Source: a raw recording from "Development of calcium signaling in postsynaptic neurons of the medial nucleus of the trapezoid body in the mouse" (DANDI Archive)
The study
The MNTB is an auditory brainstem relay of glycinergic neurons, each driven by a giant glutamatergic synapse, the calyx of Held. The authors image calcium in slices from mice aged one day to three weeks, spanning hearing onset (about day 12), while giving receptor agonists or trains of electrical stimuli.

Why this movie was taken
It is one of many recordings made to compare calcium signalling through different receptors across ages; it was not chosen for what it shows. Here NMDA, agonist of NMDA-type glutamate receptors, is applied to the MNTB of a male mouse at postnatal day 14. Time and dose are not stored. Left: widefield GCaMP fluorescence (brighter when calcium rises), not bleach-corrected. Right: dF/F against the first 40 s, roughly bleach-corrected, smoothed; dark grey is no change, black -8.8%, white +26.3%. There, paired light and dark edges suggest tissue movement, slowly darkening cells may be bleaching, and horizontal bands or uniform shifts may be optical. Motion is uncorrected. 100 frames, every second raw frame, about 6 s apart, 0 to 594.6 s; pixels binned 4x4. Scale not recorded; the view may be rotated or mirrored.

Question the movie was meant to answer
Does calcium change in MNTB cells during the NMDA recording at this age, and if so when, in which cells and for how long?

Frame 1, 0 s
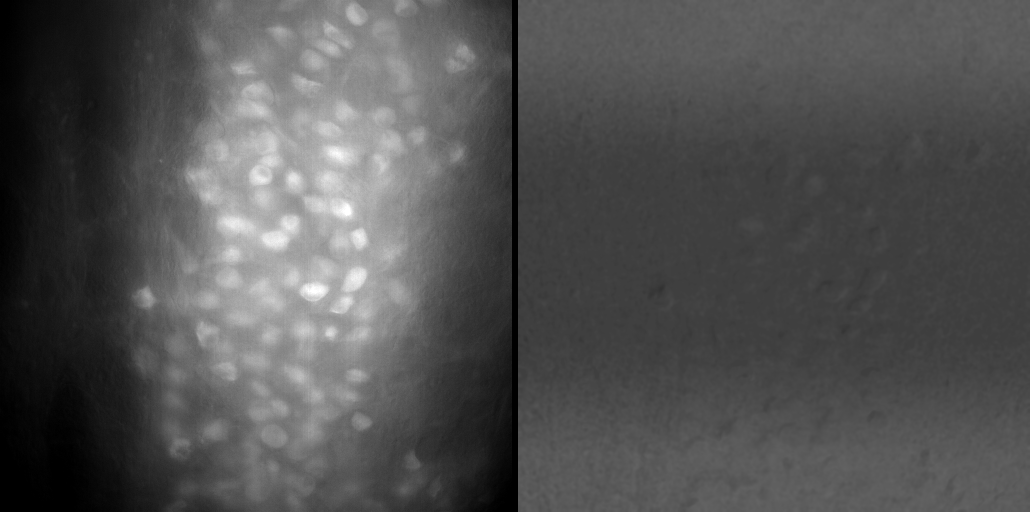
The principal neurons of the MNTB are sitting at rest, packed as rounded cell bodies in a column of tissue with dimmer neuropil and probably fibre tracts on either side. Each one is normally driven by a single calyx of Held from a globular bushy cell of the opposite cochlear nucleus. Glutamate from the calyx opens fast AMPA receptors, the neuron fires with precise timing, and it releases glycine onto its targets. NMDA receptors add a slower, calcium-permeable current, partly blocked by magnesium near resting potential. Earlier work differs on whether this current shrinks or is maintained as hearing begins, and MNTB neurons are reported to change from GluN2A/2B to mainly GluN2A/2C receptors (cited in PMC5541344); receptors with GluN2C are less sensitive to magnesium (PMC10168349). At P14, about two days after hearing onset, the experiment asks how much calcium NMDA can still bring in, directly or through depolarisation and voltage-gated channels.

GCaMP already lights many somata unevenly. That spread could reflect expression, depth or resting calcium, so a bright cell is not necessarily an active one. A few somata show a darker centre, consistent with GCaMP kept out of the nucleus, while others look filled. Against the baseline, no soma stands out with a clear calcium rise; the faint paired edges fit slight tissue movement, and the broad bands crossing cells and neuropil alike are probably optical.

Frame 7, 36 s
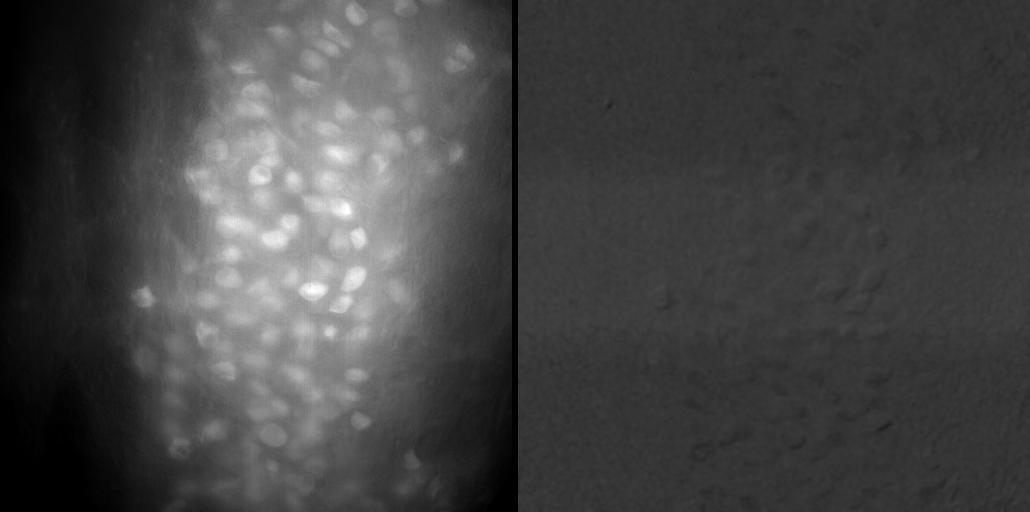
The principal neurons stay at rest through these 36 s. The same somata keep the same relative GCaMP brightness, and none shows a whole-cell rise above baseline that lasts from one frame to the next. The slice is creeping slowly: paired edges around the somata fade by 12 to 18 s, then return by 36 s. That fits cells sliding past their average position rather than changing calcium.

This quiet is expected. In slices, calyces are usually cut off from their bushy cell bodies, so they bring in little spontaneous firing, and MNTB neurons at this age seldom fire without input. With the membrane near rest, magnesium would also keep any NMDA receptors mostly blocked. The drug has probably not reached the cells yet, though its timing is unknown. Because these frames form the baseline, steady calcium would not show, and brief single-spike transients could fall between samples 6 s apart.

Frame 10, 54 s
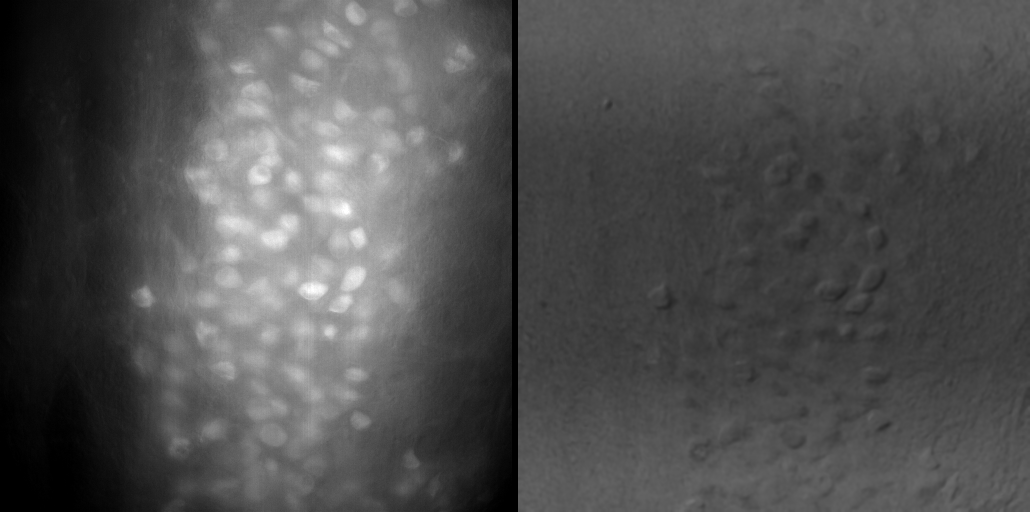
The principal neurons still show no calcium response to NMDA, and this is the first stretch that falls after the baseline, so a sustained rise would now be visible. Instead, the somata gain stronger paired light and dark edges from 42 to 54 s, with the light edge on the same side of most cells, as expected if the slice keeps creeping away from its baseline position. No soma fills in evenly, and the cells keep their relative GCaMP brightness.

The brightening at 54 s spans the nucleus and the dim tissue beside it in broad bands, so it is probably optical rather than calcium entering neurons. Either NMDA has not yet reached the cells, or it has and the receptors pass too little current, with magnesium block holding near rest. The quiet cannot separate these while the application time is unknown. Small calcium changes could also hide under the movement edges.

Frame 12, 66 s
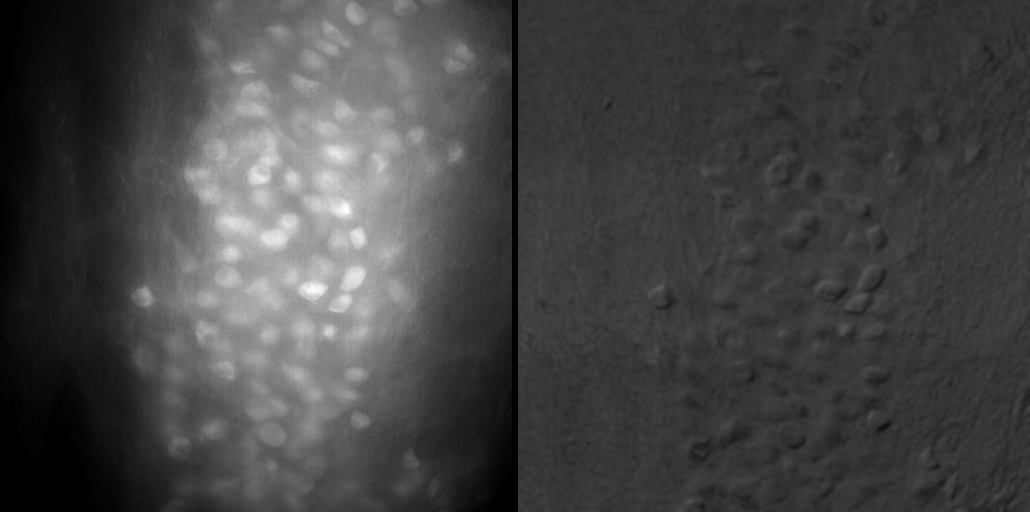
The principal neurons remain quiet through 66 s: no soma fills in with a sustained GCaMP rise, and the bright and dim cells keep their ranking. The broad brightening at 54 s is gone by 60 s from nucleus and bordering tissue alike, which supports an optical cause; NMDA-driven calcium should build in somata and usually outlast a single sample while agonist is present.

The paired edges persist and sharpen slightly, so the slice is probably still creeping. A few somata, including one near the lower end of the cell column, look a little darker than baseline. That could be bleaching or a small focus shift, and it is too weak to read as falling calcium. The neurons are therefore either still without drug or holding calcium steady despite it, and these frames cannot say which.

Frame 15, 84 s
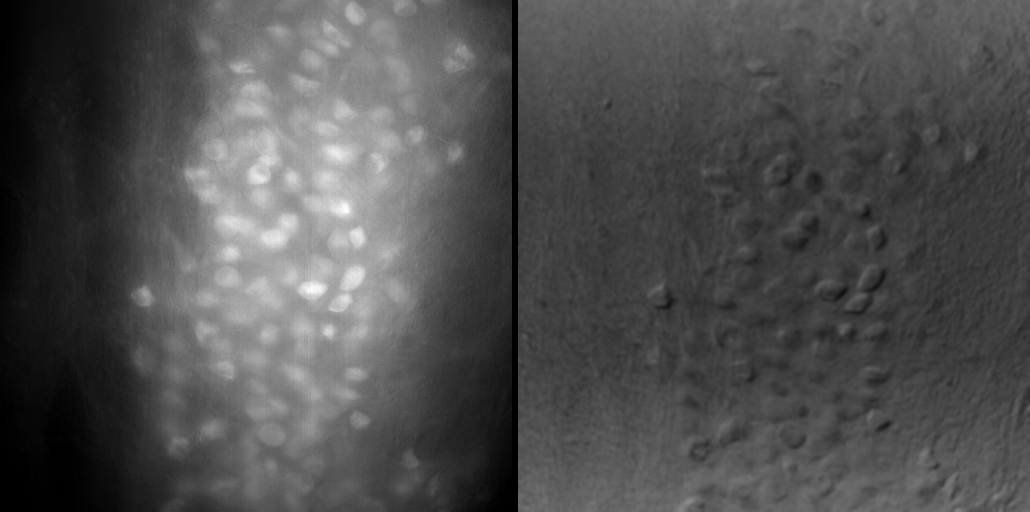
The principal neurons still do not raise their calcium: through 84 s no soma fills in with GCaMP signal, and the bright and dim cells keep their ranking. What changes is a lightening that arrives within one sample at 72 s and then holds. It is strongest toward both ends of the cell column and runs straight across into the dim tissue beside it, where few labelled cells lie. NMDA entering by perfusion should instead light somata and their dendrites, so this is probably optical. It lasts at least three samples, so persistence alone, which I leaned on at 66 s, cannot separate an optical shift from calcium; the lack of cell outlines is the better guide.

Several somata now look slightly darker than the tissue around them, which fits bleaching or slow drift better than falling calcium. Either NMDA has not arrived, or receptor current is too small to move somatic calcium detectably.

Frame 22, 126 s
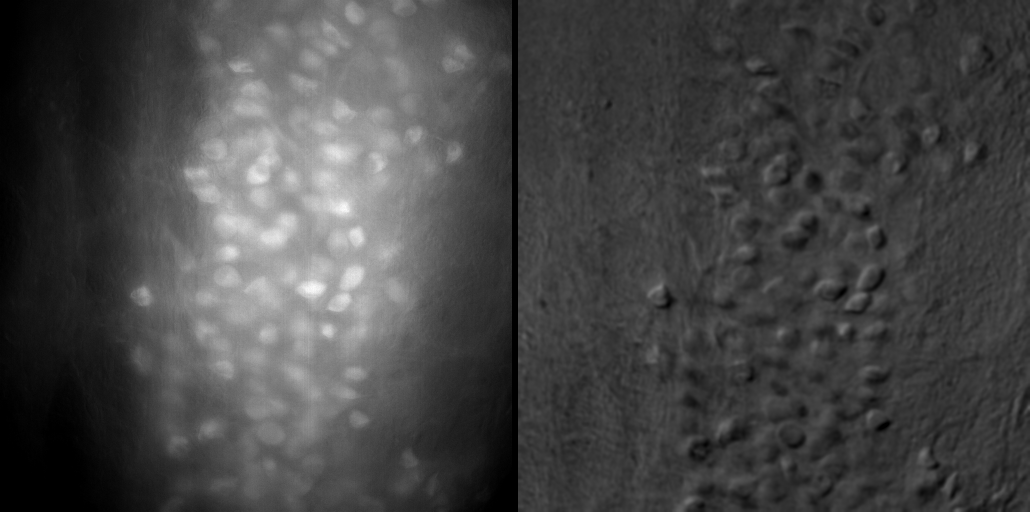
The principal neurons still show no NMDA-evoked calcium rise through 126 s: no soma brightens abruptly and stays up, and the cells keep their relative GCaMP brightness. The broad lightening I described as holding after 72 s in fact switches. It drops at 90 s, returns from 96 to 114 s, then disappears again by 120 s, over cells and dim tissue together. Such whole-field steps firm up the optical reading.

The slower change is in the somata, where paired edges deepen steadily and more cells, especially in the lower part of the column, sit darker than their surroundings. Continued slice creep explains the edges. The darkening probably reflects bleaching or a slight focus change, though a small fall in resting calcium cannot be excluded. A neighbouring pair of somata looks lighter inside, but their one-sided dark rims strengthen along with other cells' edges, favouring displacement over calcium entry. Whether NMDA has arrived remains unknown.

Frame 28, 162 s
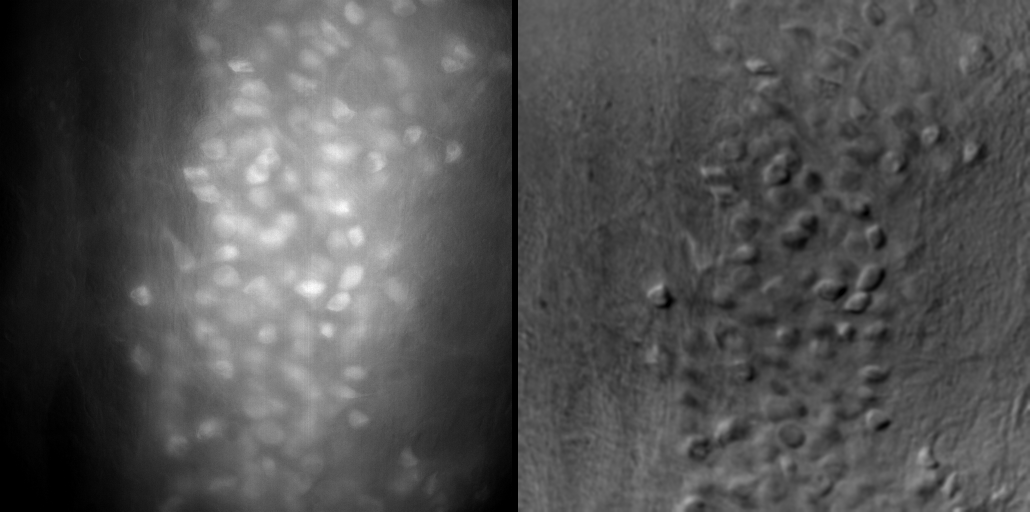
A triangular cell at the margin of the MNTB column, tapering into a thin forked process, gives the first calcium rise of the recording. Followed as the slice moves, it is flat up to 156 s, then its GCaMP fluorescence steps up by nearly 3% in the 162 s sample, evenly within its own outline and against a change of under 1% in the tissue beside it. A fast, cell-shaped step with no dark partner edge is hard to get from a creep that is far slower and had gone on for over two minutes without producing one. It could be a neuron with its dendrites; a glial cell carrying GCaMP is less likely but possible.

The dim tissue on the opposite flank also begins to lighten, by about 2%, in the same sample. Unlike the earlier optical steps it is not banded toward the two ends, so it is probably calcium in neuropil or out-of-focus cells, though an optical cause is not excluded. The principal neurons themselves rise by only about 1%, no more than the tissue around them. Agonist beginning to arrive would explain a first responder followed by its neighbours, but one sample cannot decide it. The shared drop at 150 s, reversed at 156 s, remains probably optical.

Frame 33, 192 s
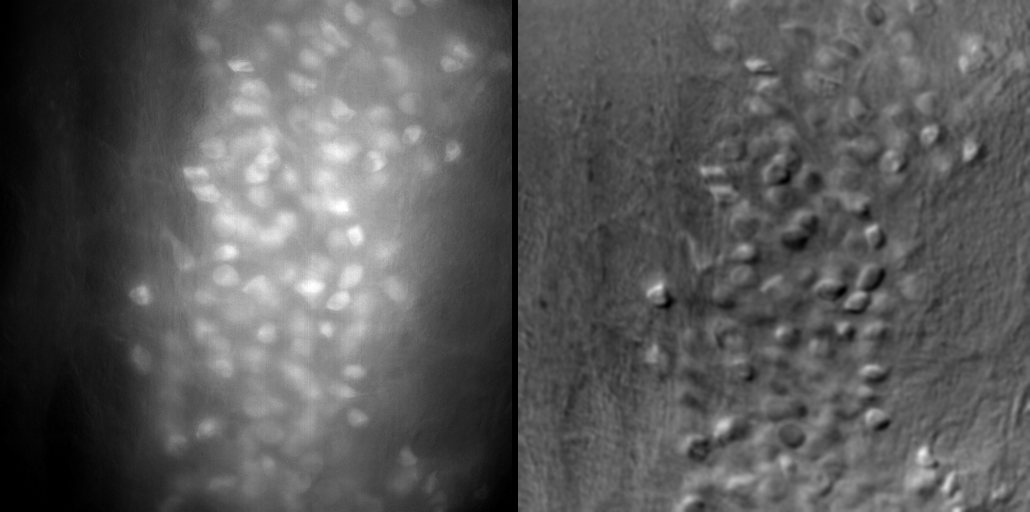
The principal neurons are now taking up calcium. From 168 s, somata fill one after another across the column and along its margins, each brightening evenly over its whole body once followed with the moving slice. They differ in speed and size: an isolated soma outside the column climbs from 1% at 162 s to nearly 5% by 186 s, a cluster at the far lower corner gains about 7%, and many cells in the middle of the column have gained only 1 to 2%. The triangular cell at the margin reaches about 4.5% at 168 s and then eases slightly, so it responded earlier than most somata.

The slice had crept at nearly the same pace for two and a half minutes without filling any cell, so movement does not explain the change. The field-wide dip at 186 s, probably optical, only interrupts it. A patchy onset over half a minute fits NMDA washing in, with cells differing in access, receptor number or depolarisation that relieves magnesium block, although the application time is not stored. The tissue on the far flank has levelled off at about 3 to 4%, so different parts of the slice follow different courses.

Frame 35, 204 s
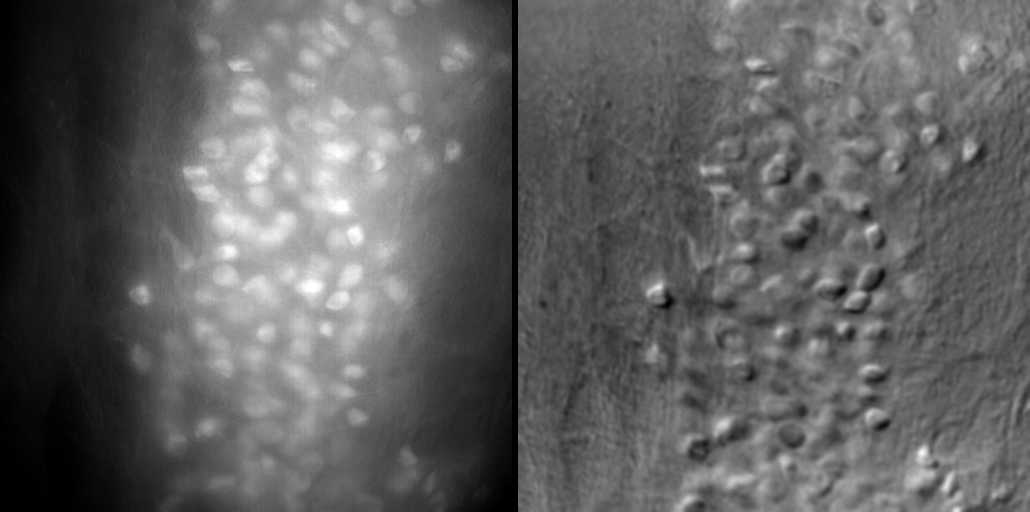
The calcium rise spreads from scattered cells to the whole MNTB column in these 12 s. The centre of the column, which the optical steps hardly touch, doubles its gain from about 2.6 to 5.2%, the fastest climb so far. Somata that had lagged join in: the round soma midway down the column goes from about 1 to 4%. The tissue between cells brightens almost as much as the somata, so calcium is probably rising in dendrites and in neurons above and below the plane of focus, whose light widefield imaging mixes together.

The dim flanks gain well under 1%, so this is not another field-wide optical step, which raises the flanks as much as the column. Moving focus would redistribute light within the column, not add to its total. Growing NMDA concentration would recruit more cells, and their depolarisation would relieve magnesium block and open voltage-gated calcium channels; which route carries the calcium cannot be told from GCaMP. Cells that had lightened earlier, such as the isolated soma outside the column, grow only a little more.

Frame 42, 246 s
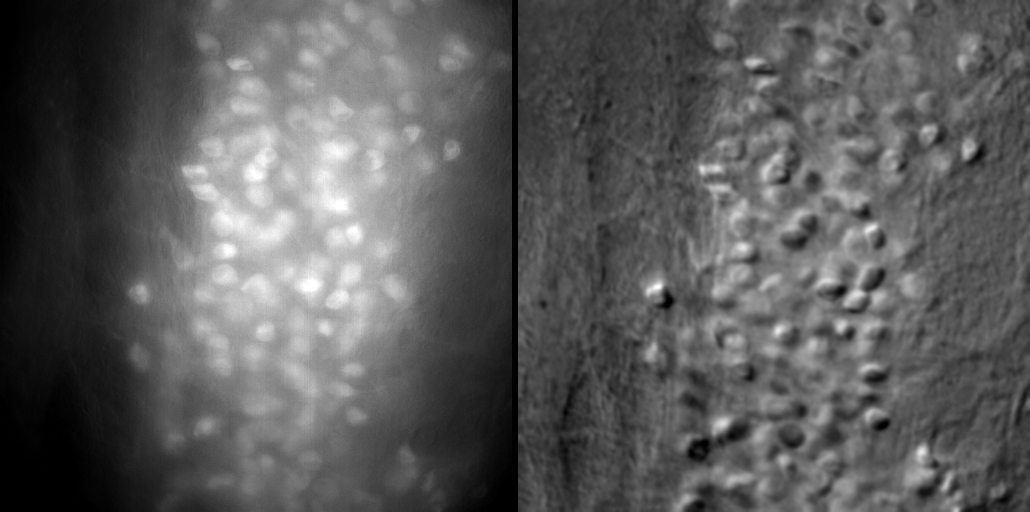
The principal neurons keep accumulating calcium, more slowly than in the burst up to 204 s. The centre of the column climbs steadily from about 5 to 8% above baseline, and the round soma midway down it from about 4 to 8%, while its sharp-edged neighbour mainly shows light and dark sides from slice creep. The upper end of the column had almost levelled off by 204 s, so the middle and lower parts are now catching up. The gain stops at the edge of the column: the fibre-rich flank stays near 1 to 2%, as expected if the signal comes from GCaMP-labelled MNTB cells and their dendrites.

Still-rising calcium suggests agonist still building up, or entry continuing to outrun pumps and buffers. The dip at 246 s darkens the flanks and both ends of the column but not its centre, so it is probably optical. The slice creeps a little faster in this stretch and several somata soften, so focus change now confuses single cells; the mean over the column is little affected.

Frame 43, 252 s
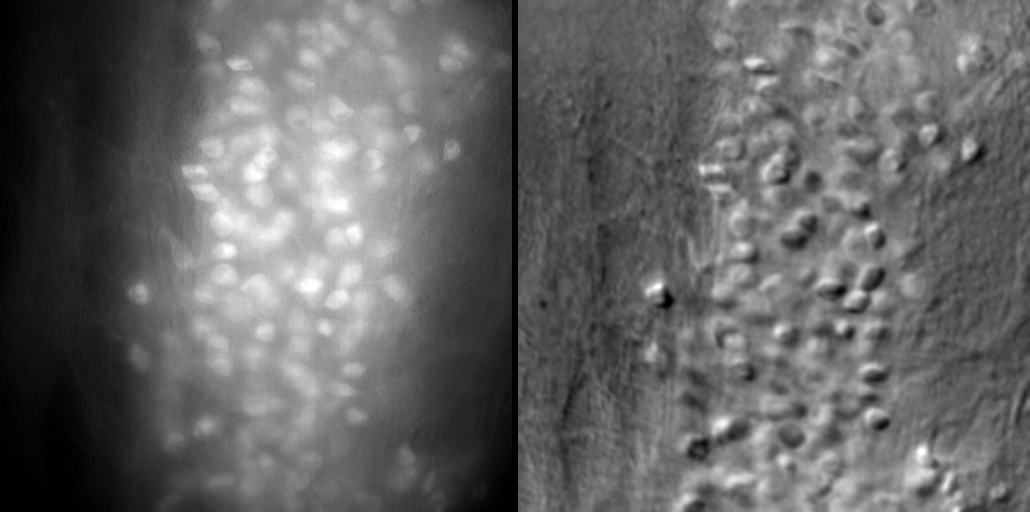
The principal neurons reach the top of their calcium rise at 246 to 252 s. The centre of the column has stopped climbing, at about 8% above baseline, with somata and the tissue between them raised together. Most somata that can be followed with the moving slice are brighter than before the rise, so the response involves most of the visible nucleus rather than a few cells. The round soma midway down the column is among the brighter gains, with a pale rim and greyer centre; cytoplasmic calcium around a nucleus that excludes GCaMP could give that pattern, as could a cell shifting in focus.

A flat top means calcium entry is now matched by pumps, exchangers and buffering, probably with receptor current no longer growing. The brightening of both ends of the column and the dim flanks in this sample only reverses the drop at 246 s, so it is probably optical. A rise of this size is modest, but out-of-focus light in a widefield image dilutes it, so the change inside each cell is probably larger.

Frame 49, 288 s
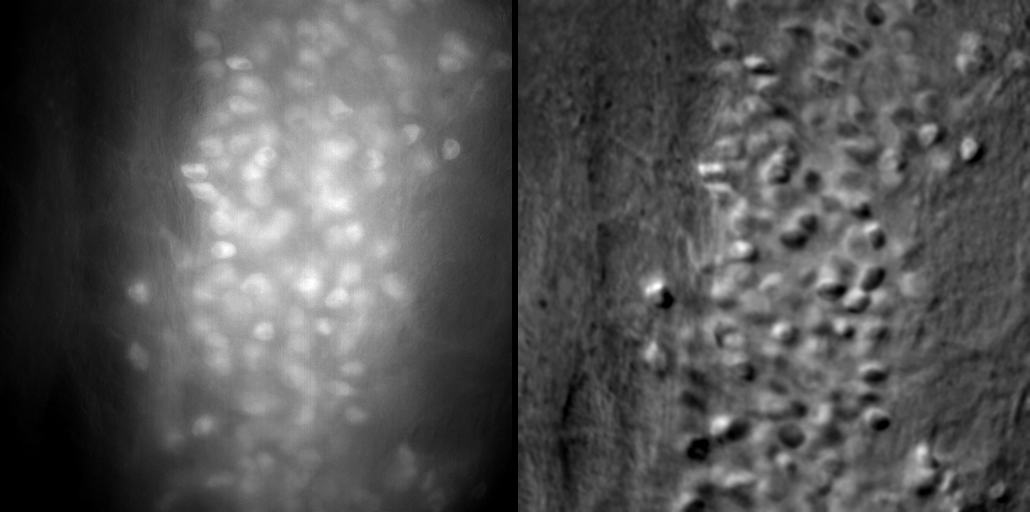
The principal neurons begin to lower their calcium, slowly. The centre of the column holds about 8% above baseline until 258 s and then slips to about 7% by 288 s, and the round soma midway down the column falls from about 8 to 6%. Such a gradual turn suggests that extrusion and uptake into stores now slightly exceed entry. Agonist starting to wash out, receptors desensitising or calcium channels inactivating could each do this, and the movie records no washout time to choose between them.

The whole nucleus still sits well above baseline, so NMDA-evoked calcium, if that is what this is, has already lasted about two minutes. The sharper drop in the last sample, at 288 s, darkens the ends of the column and the dim flanks much more than its centre, so it is probably optical rather than neurons suddenly clearing calcium. The slice keeps creeping, so light and dark sides of single cells increasingly show where they have moved.

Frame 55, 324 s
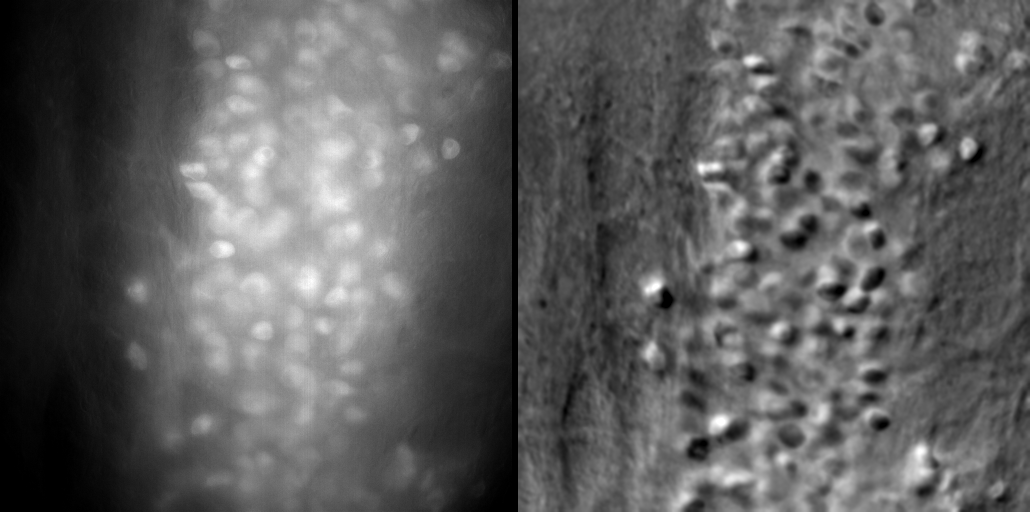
The principal neurons stay loaded with calcium while recovering only slowly. The centre of the column drifts from about 7 to 6% above baseline by 312 s, then hovers near 6.5% to 324 s, more than two and a half minutes after the first cells rose. Calcium that stays raised this long usually needs continued entry, since pumps and exchangers normally clear a neuron's cytoplasm within seconds; lingering agonist in the slice is the likeliest reason, though slow clearance in stressed cells is possible.

The brightening from 312 s is strongest at the two ends of the column and lifts the dim flanks as well, so most of it is another optical step and not a second wave of calcium. Labelled somata go on sliding together in one direction at an even pace, so the slice has not settled. Their displacement accounts for the deepening light and dark sides, whereas the raised level shared by somata and the tissue between them does not depend on it.

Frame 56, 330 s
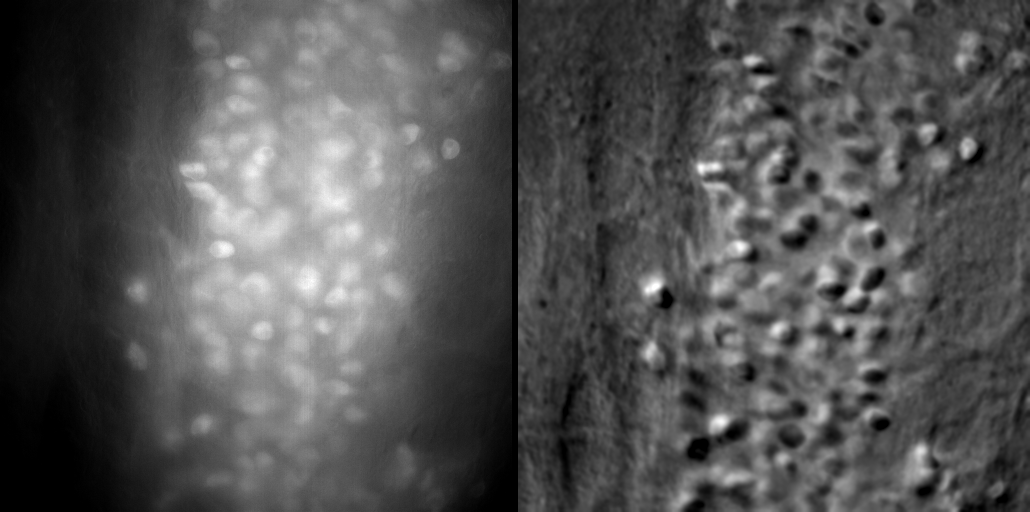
The principal neurons did not measurably change their calcium between 324 and 330 s; the centre of the column stays about 6.4% above baseline, so the nucleus is still partway through its slow recovery. The only clear difference is a darkening of both ends of the column and the dim tissue on both sides. It reverses the lightening that began at 312 s and spares the column centre, so it is probably another optical step rather than neurons clearing calcium.

The somata slide only imperceptibly in one sample, which is simply the same steady creep seen over a short time. A level this stable from one sample to the next shows entry and clearance nearly in balance, as expected if agonist is leaving the tissue gradually. Somata that look dark on one side are displaced, and should not be read as cells that failed to respond.

